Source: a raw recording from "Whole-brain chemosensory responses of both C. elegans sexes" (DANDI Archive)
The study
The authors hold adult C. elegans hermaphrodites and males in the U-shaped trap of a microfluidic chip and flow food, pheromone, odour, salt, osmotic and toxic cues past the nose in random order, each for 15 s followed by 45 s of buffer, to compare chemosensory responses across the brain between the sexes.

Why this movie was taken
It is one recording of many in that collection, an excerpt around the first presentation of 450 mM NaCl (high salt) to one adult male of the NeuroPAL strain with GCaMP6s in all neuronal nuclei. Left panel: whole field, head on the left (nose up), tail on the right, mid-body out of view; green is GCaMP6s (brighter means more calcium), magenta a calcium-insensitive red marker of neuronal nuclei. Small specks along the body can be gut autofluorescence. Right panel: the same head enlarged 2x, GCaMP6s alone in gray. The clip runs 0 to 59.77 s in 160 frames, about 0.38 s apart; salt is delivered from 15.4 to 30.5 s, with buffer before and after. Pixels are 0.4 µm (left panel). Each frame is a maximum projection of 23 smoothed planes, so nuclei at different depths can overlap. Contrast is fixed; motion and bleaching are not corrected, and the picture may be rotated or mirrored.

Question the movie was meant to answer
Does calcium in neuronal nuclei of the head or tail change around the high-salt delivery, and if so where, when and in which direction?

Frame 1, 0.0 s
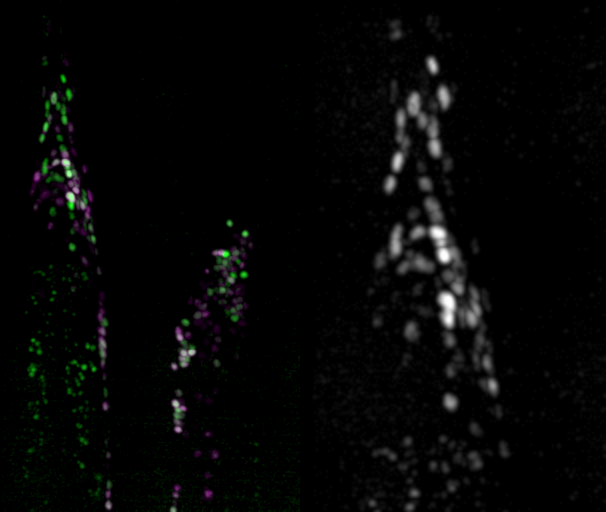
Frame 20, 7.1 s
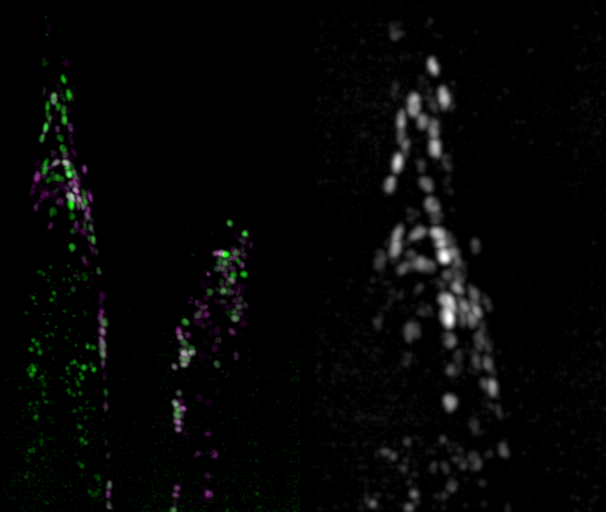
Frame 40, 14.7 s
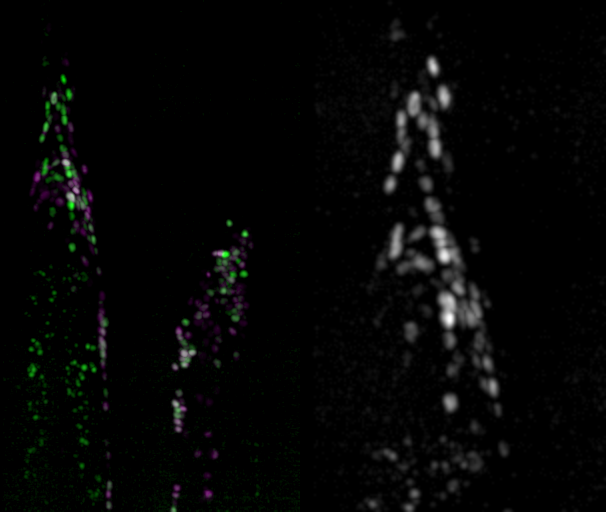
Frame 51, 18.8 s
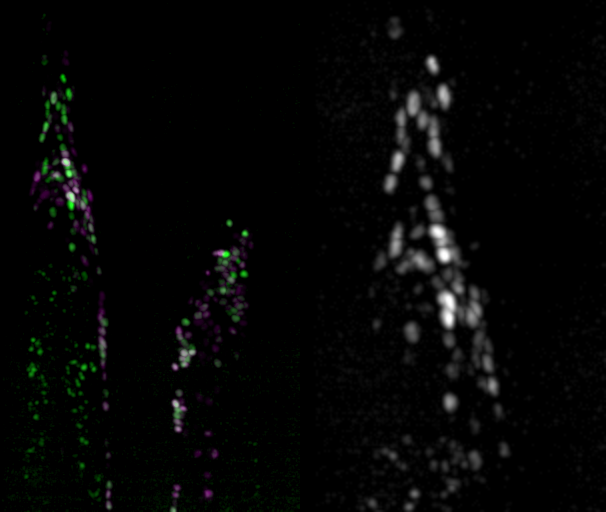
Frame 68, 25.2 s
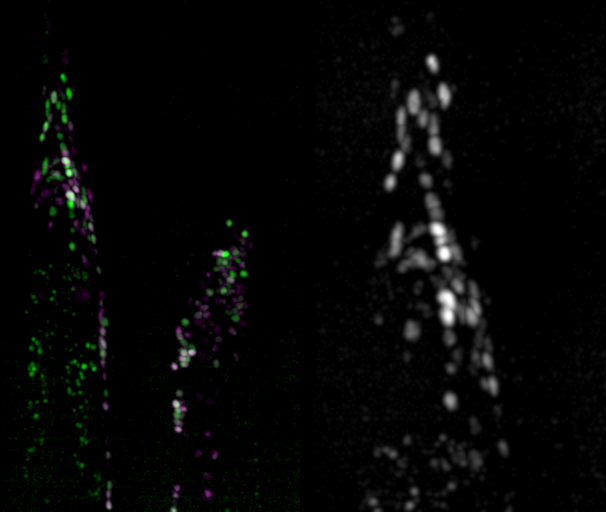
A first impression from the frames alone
A head-to-tail group passes through two low and high states, and the first upswing starts before salt. Seen: the group falls in buffer to a low near 12 s, rises from about 12 to 13 s (salt arrives at 15.4 s), stays high until about 30 s, falls to a second low near 41 s and rises again in buffer to about 50 s. Known from other work: AVA command interneurons in immobilised worms show long spontaneous high states. Inference: a shared motor-command state probably reaches cord motor neurons. Averaging around the cue could make this look like a sustained salt response. Cell identities are unknown, and barely two cycles cannot establish a rhythm.

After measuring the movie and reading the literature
Head-to-tail state begins switching before salt arrives
In one trapped male worm, a minority of nerve cells from head to tail brighten together while another set dims, and most of them begin this switch about three seconds before the logged arrival of salt, so the switch did not start as a response to the salt.

Whether this state is tied to the cue cannot be settled here: each movie holds one presentation, cells are unnamed, and only projections are available. What can be tested is the order of events in one male, and there the first reader is largely right.

A set of nuclei in the head, ventral cord and tail dims to a low near 12 s, brightens, stays high until about 30 s, dims to about 41 s and brightens again. An opposing set does the reverse. They are a minority: 14 and 15 of 72 active ROIs, out of 194. When cells were chosen only from 20-60 s and then examined before salt, 8 of 11 in-phase cells rose, 2 fell and 1 was flat; 9 of 15 opposing cells fell, 6 were flat and none rose. The group turns at 12.3 s, and at 12.2 s in green alone, against salt logged at 15.4 s. The rise generally does not steepen at salt. Head drift that accompanies cue flow begins at 14-17 s in four of six movies, supporting the log to within 1-2 s.

Several measurements go the other way. One strongly modulated head nucleus (69,172) begins only at salt, and only 1 of 3 held-out in-phase head cells rises early. The likely flank nucleus does not follow the second low. The second fall turns at 30.3 s, at salt removal, though neither of the two other salt males falls then. State changes near 14 s in other movies keep a valve effect possible.

Could processing create it? Maximum projection can merge nuclei at different depths, so single cells may be mixtures, but it cannot easily make separated head, cord and tail nuclei change together or oppositely. Averaging is not needed, since single cells show it. Clipping flattens the brightest plateaus. Tail dips are movement. The supposedly inert magenta channel carries the same dynamics in six of six movies, so labels or channels are mixed; direction is unresolved. Excerpting matters most: 60 s from a long recording cannot show how often such switches fall before a cue by chance.

Head activity explains tail and cord activity beyond a shift null in six of six movies, with few tail cells in two. This fits the nervous-system-wide command cycle reported in immobilised hermaphrodites (PMC7014571) and weakly stimulus-tied AVA/RME clusters (PMC13661047). Motor-command identity is inference. What remains is one male example of a known phenomenon and a caution about cue-aligned averaging. The source paper could not be read.

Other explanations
1. Started before salt, ended by salt removal or by the flow change. For: turn at 30.3 s; all 8 cells examined decline at 30.5-34 s. Against: 0 of 2 other salt males fall then. About 0.35 as a modification of the best account; one presentation cannot decide.
2. Salt-evoked with a late log. Needs an error of 3 s; the drift hinge here is 14.1 s, still 1.8 s after the turn. Nucleus 69,172 does start at salt, so some cells may add a salt response. About 0.07 for the group.
3. Valve or pressure event before delivery. For: up-crossings at 13-14 s in this worm and other3 and in one nucleus of other4, population change near 14 s in 3 of 6 movies, and a drift hinge at 14.1 s here. Against: the turn is at 12.3 s and the opposing set turns near 10 s; no common switch in other2, other5, other6. About 0.15.
4. Motion, focus, bleaching. Stable ROIs change by +0.009 (magenta, noise se 0.004) and +0.025 (green, se 0.020); groups move oppositely. Explains tail dips only. Below 0.05.
5. Rhythm: lows 29 s apart, two cycles, untested.
6. Mixed or swapped channels: likely, direction unresolved since intercepts had both signs in all six movies. Does not alter timing, which both channels show.

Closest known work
Nearest opened: PMC7014571 (Neuron 2020). Same: in immobilised worms a slow cycle spans head ganglia, ventral cord and tail ganglia with opposing forward and reverse groups. Differs: hermaphrodites under tetramisole, no salt. What is left as new is small: one adult male, and a switch that starts just before a salt cue.
PMC13661047 (opened; eLife 2026). Same: anticorrelated AVA and RME clusters, prolonged and weakly tied to stimulus onset, in worms in a microfluidic trap, with buffer-to-buffer controls. Differs: head only, bacterial stimulus.
PMC6624016 (not opened): motor-command loops. PMC8429449 (not opened): ASE and ASH salt responses.

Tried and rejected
- First version's '8 of 8 cells rise before salt' used cells chosen on the whole trace, including the tested interval; replaced by held-out selection, 8 of 11.
- Green alone as calcium: noisy, and magenta carries the same dynamics.
- Channel-swap proof by intercepts and R/G ratios: mixed signs, undecided.
- Tail dips as calcium: movement.
- Population change around cue onset as a locking test: high at many times, inconclusive.
- Head drift as a cue clock: usable in 4 of 6 movies.
- Rhythm: only two cycles.

